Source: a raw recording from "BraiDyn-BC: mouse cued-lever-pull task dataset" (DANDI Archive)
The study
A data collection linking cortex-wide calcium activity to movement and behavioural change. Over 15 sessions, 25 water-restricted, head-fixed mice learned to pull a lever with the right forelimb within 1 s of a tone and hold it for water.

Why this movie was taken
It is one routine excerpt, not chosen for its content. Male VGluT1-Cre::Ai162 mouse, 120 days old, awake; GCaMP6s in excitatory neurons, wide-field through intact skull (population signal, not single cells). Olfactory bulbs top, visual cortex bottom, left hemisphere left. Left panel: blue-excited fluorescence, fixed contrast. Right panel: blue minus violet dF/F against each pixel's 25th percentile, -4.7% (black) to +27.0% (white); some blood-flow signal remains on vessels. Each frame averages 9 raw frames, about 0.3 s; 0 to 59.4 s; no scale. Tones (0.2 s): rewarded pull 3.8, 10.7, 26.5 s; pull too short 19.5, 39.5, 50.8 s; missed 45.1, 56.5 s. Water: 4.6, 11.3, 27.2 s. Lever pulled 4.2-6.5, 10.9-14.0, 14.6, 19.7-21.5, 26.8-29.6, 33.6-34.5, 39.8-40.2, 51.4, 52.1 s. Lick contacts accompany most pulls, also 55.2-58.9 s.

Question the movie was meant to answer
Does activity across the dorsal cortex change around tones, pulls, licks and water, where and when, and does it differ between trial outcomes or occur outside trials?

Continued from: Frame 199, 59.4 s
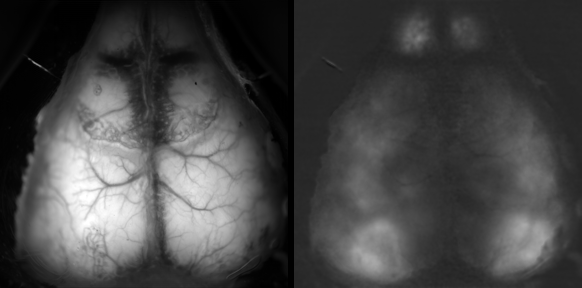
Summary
The dorsal cortex works as linked frontal, somatosensory, retrosplenial and visual areas. GCaMP6s reports their pooled excitatory activity, blurred over about a second. Around the rewarded pulls (5.1, 11.4, 27.6 s) and the first too-short pull (20.1 s), frontal, somatosensory and visual cortex rose together on both sides. Activity then narrowed to paired patches, probably hindlimb-trunk cortex, while frontal cortex often fell below baseline. An uncued pull (33.6–35.1 s) and a brief failed pull (40.2–41.4 s) ran similar sequences, but the pulls after 51 s, which had no lick contacts, recruited the patches without a broad frontal rise.

Between trials, visual and retrosplenial cortex surged at 24.3 s. Frontal cortex surged at the first miss (45.3 s) and collapsed by 45.9 s. The network then cycled between visual-frontal surges (46.8, 48.3, 50.1 s) and deep suppression, with hindlimb-trunk cortex low or near baseline. From 54.3 s activity moved to lateral, probably face and whisker, cortex and persisted through licking. By 59.4 s visual cortex and the bulbs were bright as licking ended.

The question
The movie answers this partly. Activity clearly changes around trials: broadly near most pulls (5.1, 11.4, 20.1, 27.6, 40.2 s), then in hindlimb-trunk cortex (15.0, 28.8, 52.8 s). The broad rise does not need water: it began before delivery (4.2, 26.7 s) and occurred without it (20.1 s). Nor does it need a tone: at the uncued pull, frontal and lateral cortex rose 0.3–0.6 s before lever and lick contact (33.0 s). Tone, pull and licking otherwise overlap too closely to separate, and no tone response was consistent. Lateral activity accompanied licking (57.6 s) but began before it.

Both misses lacked the strong hindlimb-trunk stage, yet differed frontally (45.3, 57.6 s). Rewarded and too-short trials showed no consistent difference, and with three, three and two trials, outcome effects remain untested. Activity outside trials is clear (0.0, 24.3, 38.7, 48.3, 50.1 s) and can match or exceed trial responses in strength.

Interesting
1. Visual surges with hindlimb-trunk cortex quiet occurred at 24.3 s and then about every 1.5–2 s from 46.8 to 50.1 s; at 46.5 and 49.8 s visual cortex led. Body load was only 0.2–0.3 times average, so whole-body movement is an unlikely cause. The surges are clear, but three peaks cannot establish a rhythm, and drowsiness was not measured. Pupil and face video with cortical electrodes, across many sessions, could test it.

2. Hindlimb-trunk activity was bilateral and followed the body-load record closely (correlation about 0.9 across thirty 2 s averages, and 0.8–0.9 in this mouse's resting and next-day recordings). It outlasted the last pull by nearly 2 s (54.0 s) while load stayed high. It may report posture or body effort more than the right forelimb's command. I am fairly confident of the movement link, less of the area's identity, and vessel signal on the midline correlates as well, so some residue is possible. During licking the load was above average while these areas were quiet (57.6 s), so the body part matters. Body video, separate load sensors for each limb and somatosensory mapping would test this.

3. The bulbs often brightened as frontal cortex fell (22.5, 36.3, 41.4 s), but both fell together at 47.7 s and rose together at 50.4 s. Bulb activity tended to be high, and frontal activity low, in the 2 s after body movement, so a shared after-effect of movement could explain much of the opposition; sniffing may also drive the bulbs. This is tentative, since blood flow could contribute; recording breathing alongside a calcium-insensitive control fluorophore would help.

